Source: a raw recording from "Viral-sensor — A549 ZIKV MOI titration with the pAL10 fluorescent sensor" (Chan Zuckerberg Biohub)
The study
Live A549 human lung adenocarcinoma cells carrying a fluorescent Zika-virus sensor were filmed on a Dragonfly confocal: one uninfected well and wells given Zika virus at MOI 0.2, 1 or 5, with 16 fields per well. It belongs to a viral-sensor timelapse effort.

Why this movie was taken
It is one field of well 06 (MOI 0.2, the lowest dose), not chosen for what it shows. Left panel: sensor fluorescence (white). Right panel: label-free phase of the same field, one plane. From general knowledge, not the record: such sensors are anchored in the endoplasmic reticulum and move into the nucleus once cut by the viral protease. 100 frames, 30 min apart, 0 to 49.5 h after the first frame; time since infection is not recorded. 0.412 µm per pixel. Fluorescence is a projection that may not span the cells' whole depth, shown at gamma 0.7 with fixed contrast; the brightest parts can saturate. Bleaching, drift and focus are uncorrected. Fields of one well may overlap, so they are not independent replicates.

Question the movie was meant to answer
Does the sensor's location or brightness, or the cells' number, shape or behaviour, change over time at this virus dose, and in which cells?

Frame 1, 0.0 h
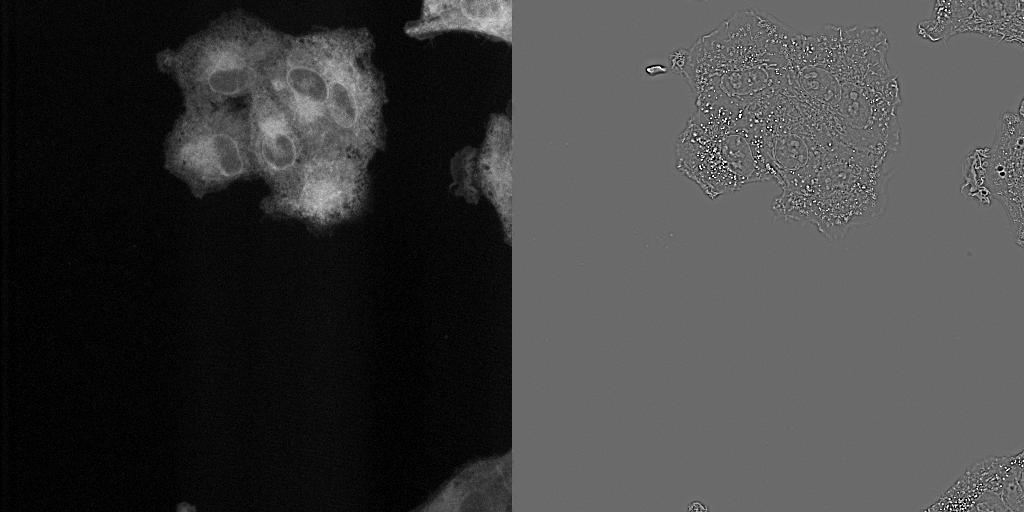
These A549 lung epithelial cells carry a sensor that reports Zika protease activity, and at the start it looks uncut in every cell whose nucleus can be judged. Sensors of this kind are generally tethered in the ER membrane. Zika replicates on that same membrane, and once its RNA is translated, the NS2B-NS3 protease cleaves the viral polyprotein; it should also cut the tether, freeing the fluorescent part to enter the nucleus. Nuclear filling would therefore report viral protein production, a step later than entry.

Here the sensor fills a fine cytoplasmic meshwork, is densest beside the nuclei and outlines each visible nucleus with a thin rim, as expected because the outer nuclear envelope is continuous with the ER. The nuclear interiors are dimmer; the faint signal within them may come from ER above or below in the projection. One bright cell at the island's lower margin shows no clear nuclear outline, so its state is uncertain, perhaps because thick ER covers the nucleus.

About six cells form a flat, cohesive island with thin spread margins, visible nucleoli and many granules, beside open substrate. They look healthy, but cells at an early stage of infection could look the same. At MOI 0.2, most cells would probably escape the first round and be reached later by progeny virus.

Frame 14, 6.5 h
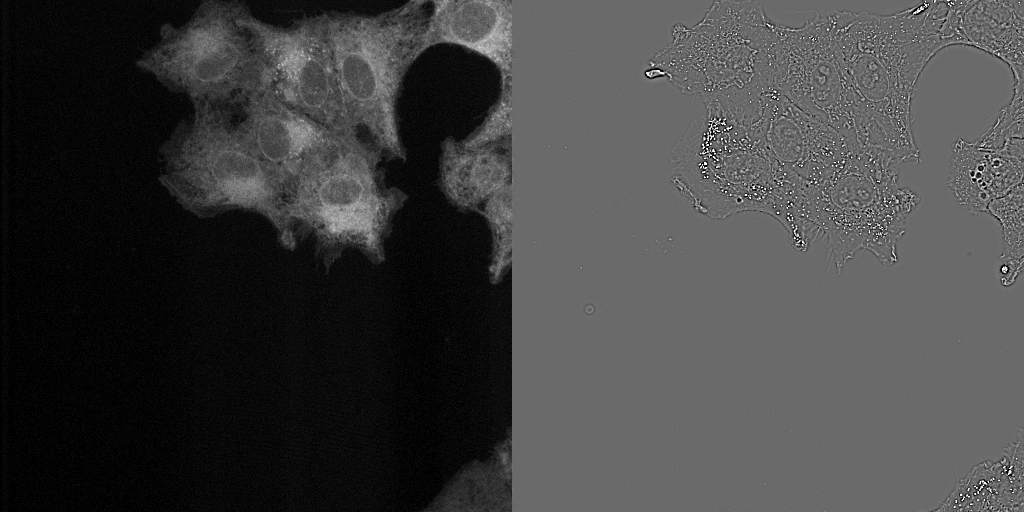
The island is crawling and joining its neighbours, while the sensor shows no clear sign of Zika protease activity. The nuclear rims persist and the interiors stay at or below the level of the surrounding ER. The lower-margin cell I could not judge is now readable: from about 2-3 h its nucleus emerges as a rimmed, dimmer oval, so thick ER was probably hiding it. Its densest ER now lies between nucleus and free edge, where the cell puts out ruffles and fine spikes, as in a cell polarised toward open substrate.

By 3 h the upper neighbour has touched the island, and the contact widens into a bridge above a smooth concave edge, the shape expected of a margin under actomyosin tension.

Small bright sensor puncta gather beside the nuclei of two central cells from about 3-4.5 h. They could be lysosomes taking up sensor or locally remodelled ER. Similar puncta also form in uninfected cells of this experiment, so they are no sign of virus by themselves. The six island cells neither divide nor die, consistent with no infection or an early stage of it.

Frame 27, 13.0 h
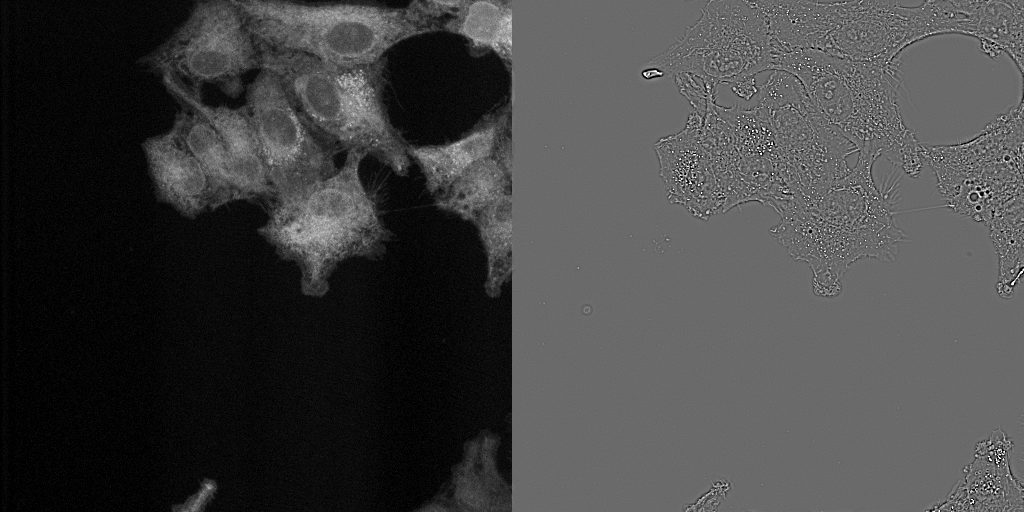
The island's cells are still cycling and crawling. The lower-left cell elongates, then by 10.0 h contracts into a compact body trailing retraction fibres, with its nuclear rim lost, and by 10.5 h is two rounded cells: mitosis, which disassembles the nuclear envelope. The upper-left cell rounds around a sensor-free zone at 11.5 h and is two cells by 12.0 h. All four daughters spread again with dim nuclei. At the upper right, another cell rounds around such a zone at 8.0 h and splits by 8.5 h. These cells show no virus-imposed arrest, but division does not exclude early infection.

One upper-right daughter rebuilds a rimmed nucleus by about 10.5 h, then loses that contrast from about 12 h, and at 13.0 h its nucleus outshines most of its cytoplasm. It is the first candidate for protease-released sensor. Because this comes within 5 h of mitosis, its mother was possibly already infected. A thick or rounded cell could look similar, so the signal must persist. The other readable nuclei remain dim.

The lower-margin cell bridges to its right-hand neighbour around 10 h, then pulls away, leaving fine tethers; its dense ER swings back toward open substrate, probably as its polarity turns. The puncta persist in two central cells.

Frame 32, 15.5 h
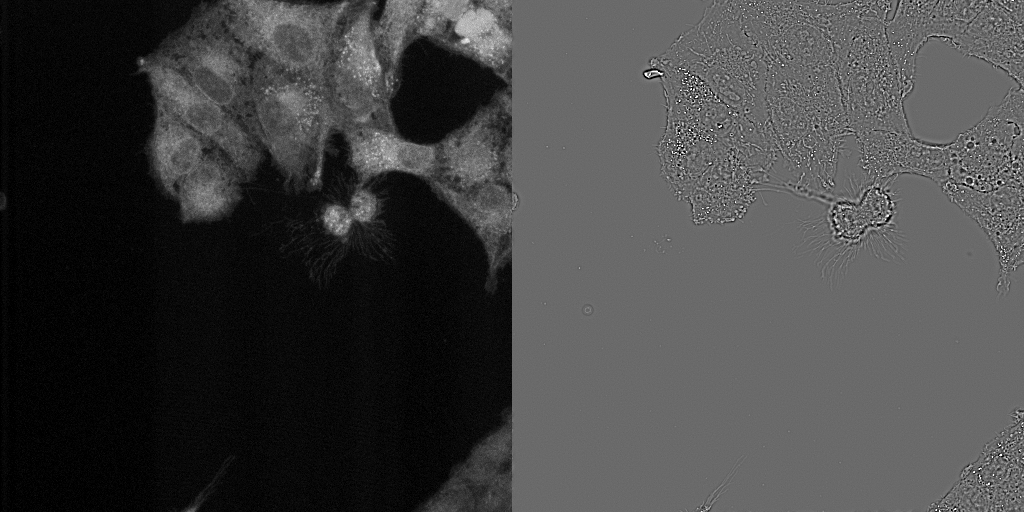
The lower-margin cell divides, so whatever its infection state, it can still complete mitosis. It is still spread at 14.5 h. By 15.0 h it draws in its margins with its nucleus still discernible, and by 15.5 h it is two rounded lobes joined at a narrow waist, most likely late mitosis or cytokinesis. Retraction fibres mark its former footprint, and a thin strand still reaches the lower-left cells. Rounding concentrates the ER, so bright lobes here do not indicate cleaved sensor.

The upper-right nucleus keeps gaining sensor, its intensity rising about 1.6-fold between 13.0 and 15.5 h, while its surroundings look flat in phase. This weakens the rounding explanation and makes protease-released sensor more likely, though an unusually high sensor level is not excluded. From 14.5 h its outline becomes lobed and a small bright body lies beside it, perhaps a nuclear bleb or micronucleus. A second bright oval edges into view beside it.

A right-hand cell, itself carrying puncta, extends to the island by 13.5 h, and the contact widens into a bridge that its nucleus enters. The upper-left cells close their gap, and their readable nuclei stay dim.

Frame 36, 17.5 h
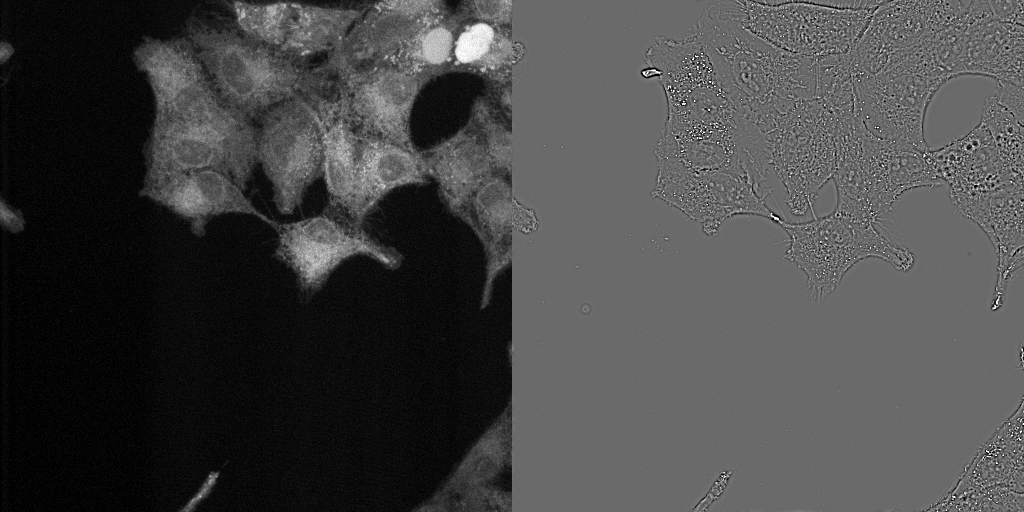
The lower-margin cell completes its division, and both daughters exclude the sensor from their nuclei as it did. By 16.0 h they are separate and already respreading, with nuclear rims visible again, so ER membrane has re-enclosed the chromatin within about 30 min. Sensor freed by protease would probably have been imported again into the new nuclei, so their dimness argues against much cleavage, though not against early infection. The daughters then part ways: the right one spreads, then by 17.0-17.5 h squeezes up between the central and bridging cells. The left stays at the free edge, packs ER toward open substrate and by 17.5 h sends out a broad-tipped protrusion.

At the upper right, the second oval nucleus, fully in view from about 16.0 h, also outshines its surroundings and brightens; the first is now near saturation, its outline smoother. Two sharply filled nuclei in a flat area strengthen the case for protease-released sensor. The first cell carried a single nucleus after its mother divided, so the second probably belongs to another cell: a neighbour or its sister, whose nucleus left view at about 12 h.

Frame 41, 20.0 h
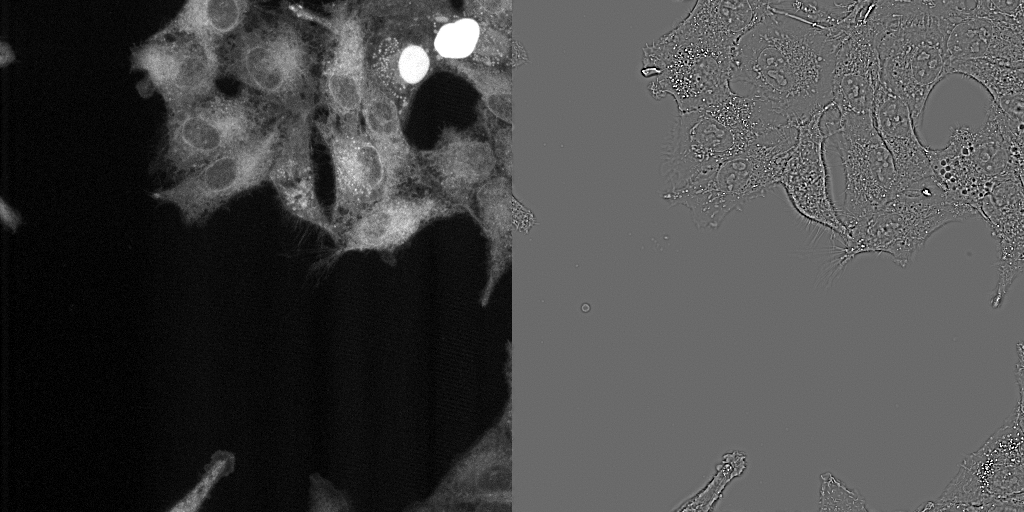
The second upper-right nucleus keeps filling with sensor: it is intermediate at 17.5 h and by 20.0 h saturates like its neighbour. The ER meshwork around it stays faint apart from puncta. A nucleus that gains sensor over hours in a flat area is best explained by protease cutting the tether and nuclear import, so active infection here is now likely, all the more because no nucleus fills this way in two uninfected fields of the same experiment. The second nucleus trails the first by roughly 2-3 h, so the two cells are probably at different stages or differ in sensor or virus load.

A neighbour at the upper edge divides: by 18.0 h it is two rounded bodies that respread by 18.5 h, and the daughter still in view has a rimmed, dim nucleus. Both daughters of the lower-margin cell also stay dim; one climbs between the central cells while the other ruffles and anchors to the right.

Between 19.5 and 20.0 h the central cell abruptly narrows, leaving retraction fibres and hiding its previously clear, dim nucleus. It may be entering mitosis or only retracting.

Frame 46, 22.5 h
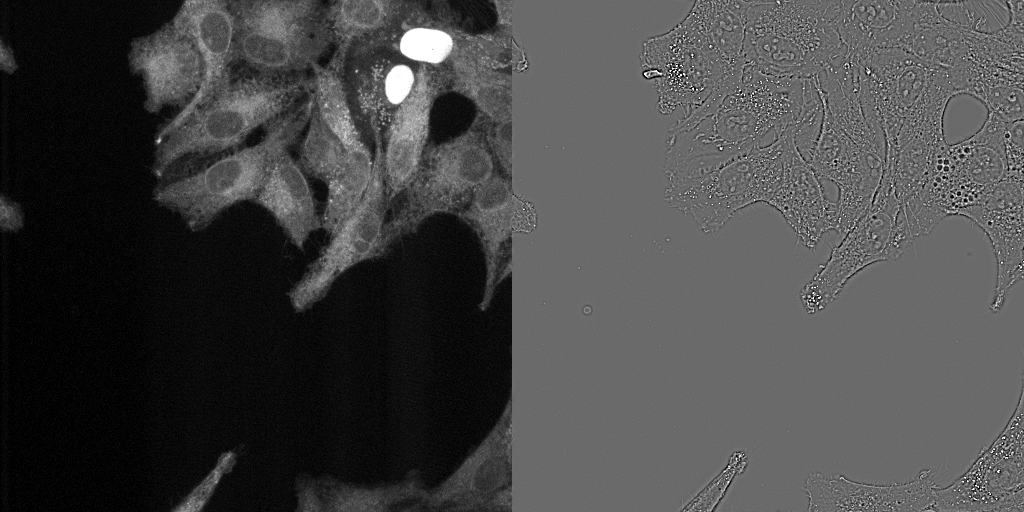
The central cell that narrowed at 20.0 h was entering division, which settles the earlier uncertainty. By 20.5 h it is two separate rounded bodies on retraction fibres. Both flatten from 21.0 h, and by 22.0-22.5 h show dim, rimmed nuclei, so nuclear re-entry of freed sensor is not evident in these daughters either.

The bright free-edge daughter moves inward and elongates beside the lower filled nucleus. A narrow cell from higher in the island slides past it to the free edge, its nucleus following, and extends a long blunt protrusion over open substrate. Both nuclei stay dim.

The two upper-right nuclei remain saturated. Beside the lower one, the cytoplasm is now a clearly bounded dim area with clustered puncta, consistent with released sensor leaving the ER for the nucleus, though low ER content or thinness could contribute. Nuclei touching this area stay dim, so spread to them is not yet detectable. One right-hand cell holds large round phase-visible bodies, perhaps vacuoles or lipid droplets, but its dim nucleus gives no evidence of protease activity.

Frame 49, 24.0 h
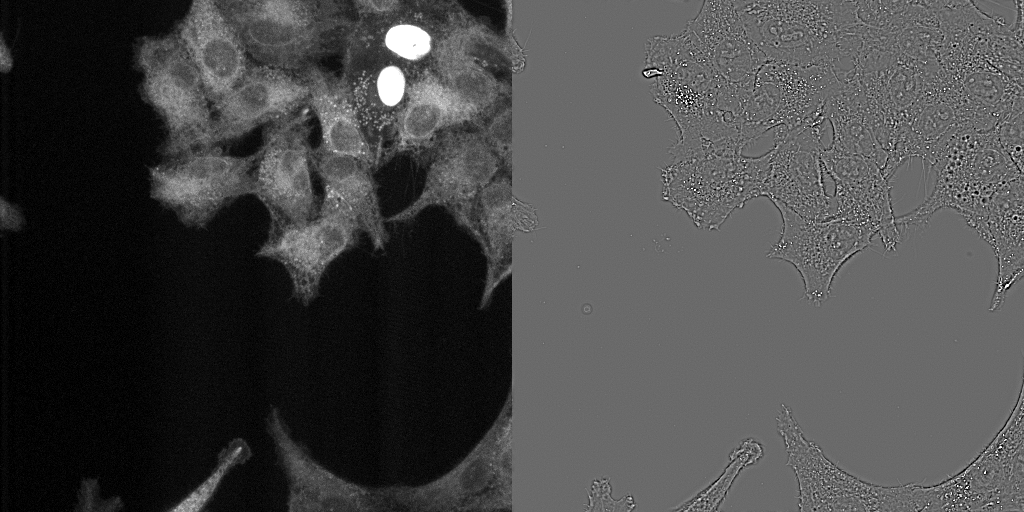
The infection signal stays confined to the two upper-right nuclei, while the uninfected-looking cells around them rearrange their contacts. Both filled nuclei remain saturated, so further sensor import would go unseen. Scattered puncta persist in the dim cytoplasm beside the lower one. The adjoining bright daughter and the puncta-bearing central cell keep rimmed, dim nuclei, so nuclear filling has still not spread to them.

The free-edge cell reorients rather than continuing outward. By 23.0 h a second protrusion opens beside its blunt front; by 23.5 h its long rear has gone and it holds a two-pronged shape, which by 24.0 h is drawn into concave margins anchored at points, as expected of a contractile cell under tension. The bright daughter also shortens. As these cells withdraw, a gap opens toward the right-hand cells, crossed by thin tethers, while the older gap higher up closes.

Below, a separate cell sends a narrow process upward by 23.0 h, then holds it as a tapered point. This movement gives no evidence of viral injury.

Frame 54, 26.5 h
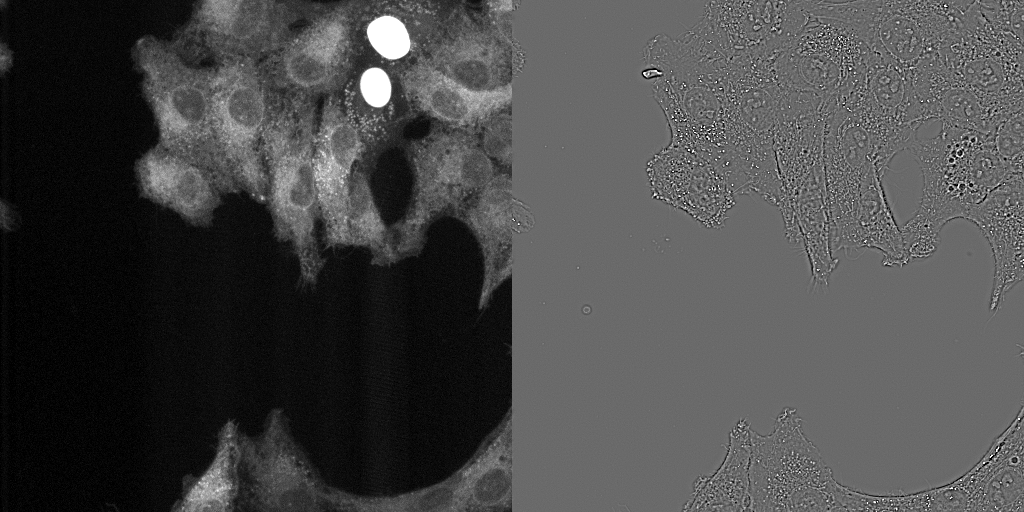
Infection still shows in only two nuclei, while the surrounding cells pull apart and rejoin. Both filled nuclei stay saturated, and the upper one looks rounder; real swelling cannot be separated from saturation spreading its apparent edge. Puncta still ring the lower nucleus in dim cytoplasm. The puncta-bearing central cell beside it, like the other readable neighbours, keeps a rimmed, dim nucleus, so protease activity there remains undetected.

The thin bridge to the right-hand cells gives way by 25.0 h, leaving tethers, and the free-edge cell left of the gap narrows to a straight-sided wedge. The bright daughter, across the gap beside the filled pair, stays spread. The right-hand side then sends a protrusion back between 26.0 and 26.5 h, re-enclosing an oval gap. The central cells align lengthwise toward open substrate, probably under shared tension, and one nucleus is lost from clear view, perhaps through overlap.

Below, the separate cell's process meets its neighbour around 25.0 h and the contact lengthens. The right-hand cell's round bodies now look larger and more clustered, possibly by fusion, but its nucleus stays dim.

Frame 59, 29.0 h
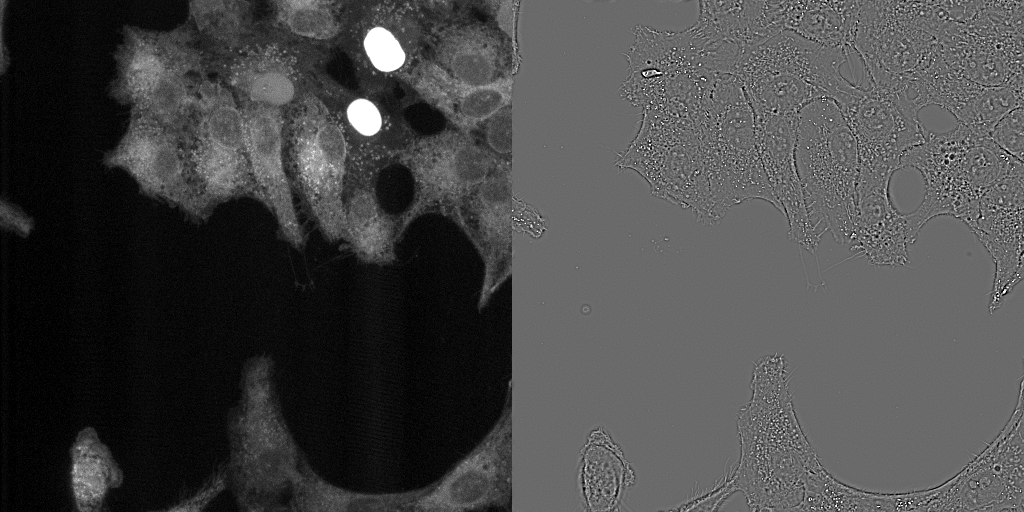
A third cell now probably shows Zika protease activity: a central cell to the left of the filled pair has begun importing sensor. Its nucleus blends with the ER at 27.0 h, stands out from 27.5 h, and by 29.0 h is a smooth, rimless oval brighter than its cytoplasm, with puncta clustered above it. The cell stays flat in phase, so rounding is an unlikely cause. This may be the nucleus I lost at 26.5 h; if so, rising sensor hid its outline, rather than overlap. The signal is still far below saturation, as expected early in cleavage. Delayed infection by progeny virus would fit, but so would slow progress of an original infection.

The two saturated nuclei draw apart as narrow gaps open near them, as two separate cells can. The bright puncta-bearing neighbour keeps a rimmed, dim nucleus, so puncta alone do not mark cleavage.

Motility continues: the narrow free-edge cell retracts its tip by 27.0 h, leaving anchored fibres, while the left-hand cells ruffle outward. Below, the separate cell extends upward as its left neighbour withdraws.

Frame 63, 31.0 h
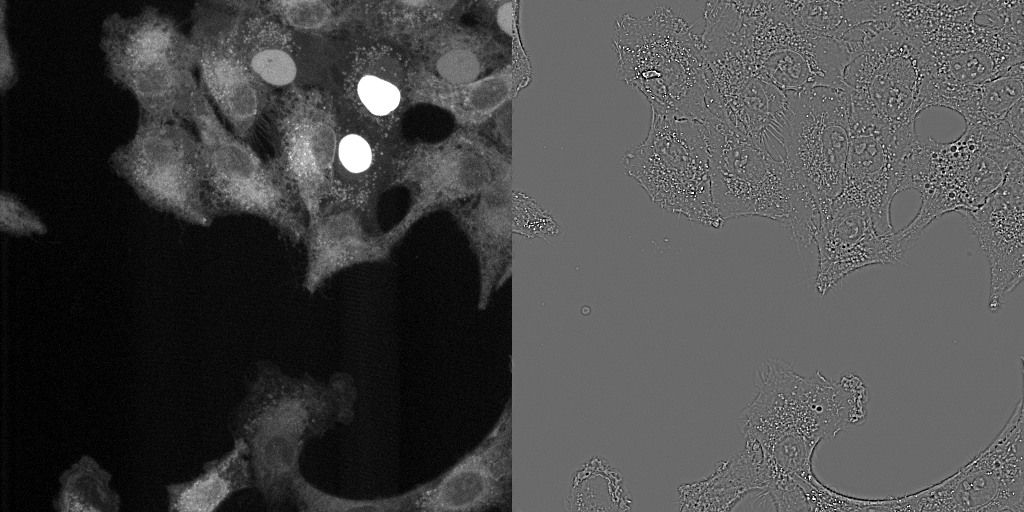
Zika protease activity now probably extends to at least one more cell. The third nucleus keeps brightening and is a smooth, rimless oval well above its cytoplasm, as expected of continuing sensor cleavage and import. Toward the right, a neighbour's nucleus that was dim and rimmed at 29.0 h blends with its ER by about 30.0 h, then outshines it by 31.0 h in a flat cell. Another bright nucleus enters at the upper-right edge from about 29.5 h, but its onset was out of view. These staggered starts fit spread by progeny virus, though slow original infections remain possible.

The upper saturated nucleus becomes angular and flattened beside a rounded, puncta-ringed zone. In other human cells Zika gathers ER into a ring-shaped replication compartment next to the nucleus [PMC13517270]. That this zone is such a compartment, or presses on the nucleus, is a guess; crowding could do the same.

The bright puncta-bearing neighbour's nucleus stays dim. The narrow cell withdraws inward, its rimmed nucleus still dim, leaving stretched tethers, while its left neighbour takes its place at the edge. Below, the separate cell's upright process abruptly collapses into a broad ruffled front after 30.5 h.

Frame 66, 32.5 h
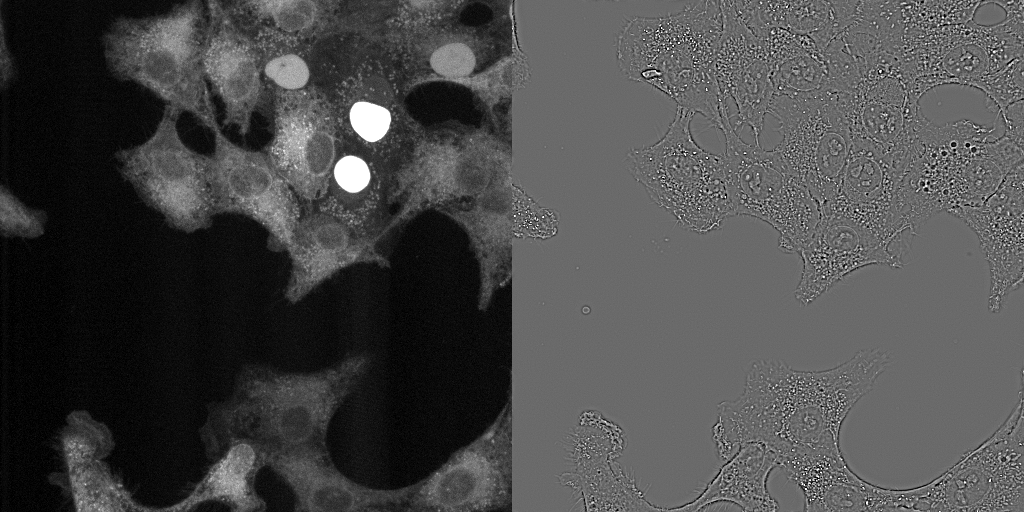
Zika protease activity advances in the cells already signalling, with no convincing new one. The right-hand nucleus that first outshone its ER at 31.0 h brightens at each step, gaining about 40% in 1.5 h, and by 32.5 h reaches roughly three-quarters of the third nucleus's intensity. The third gains only about 20% over the same time. The right-hand cell is therefore probably cleaving or importing sensor faster at its earlier stage, though a higher sensor supply could do the same. The bright nucleus at the upper-right edge moves out of view.

The lower saturated cell now shows a smooth, rounded zone beside its nucleus, ringed by puncta, like the one seen in the upper cell. Its presence in both most advanced cells makes virus-remodelled ER more plausible than crowding alone, though this remains a guess.

The bright puncta-bearing neighbour and the readable left-hand nuclei stay rimmed and dim. The left-hand cells pull apart from 31.5 h on retraction fibres, while the oval gap near the free edge almost closes. Below, the separate cell's ruffle lengthens into a pointed protrusion. These cells remain fully motile.

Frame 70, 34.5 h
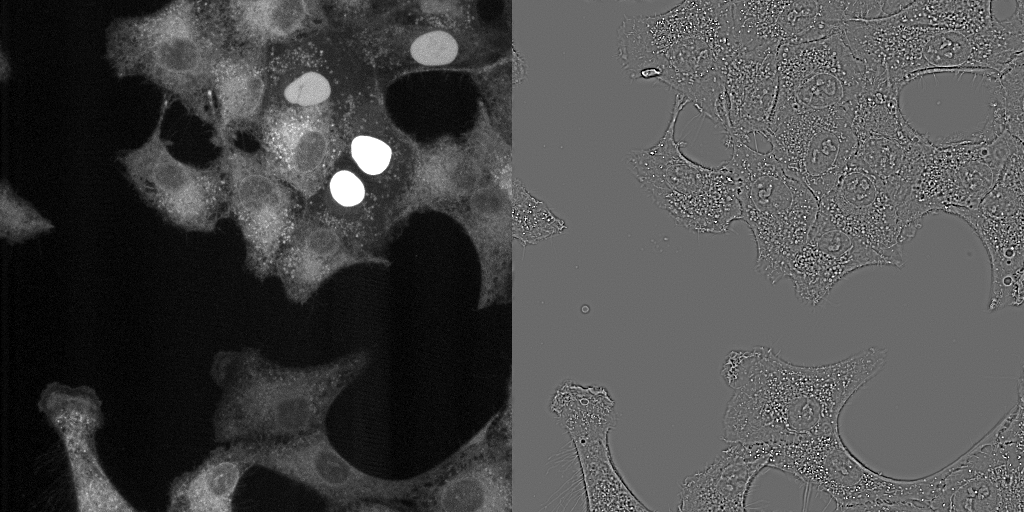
Sensor accumulation slows in the two newer infected cells, and no other readable nucleus clearly begins to fill. The third nucleus has not gained since about 33.5 h, and the right-hand one has come close to it; both are well below saturation, so import may be nearing balance with sensor supply and loss, though bleaching could hide a modest rise. The third nucleus keeps a dark cleft and becomes more pointed, suggesting a folded, deformed envelope, perhaps from crowding.

The two saturated nuclei approach until almost touching by 34.5 h, within dim, punctate cytoplasm where no boundary is resolved. They entered as separate nuclei, so the lost boundary probably means thin, closely apposed or overlapping cells. Their cytoplasm remains spread, reaching the free edge toward the right.

The bright puncta-bearing neighbour and left-hand cells keep rimmed, dim nuclei, and the gap between the left-hand cells widens beneath a thin tether. At the lower left, a cell withdraws its broad front by 33.5 h onto retraction fibres, then rebuilds a ruffled one by 34.5 h, showing that its protrusive machinery still works.

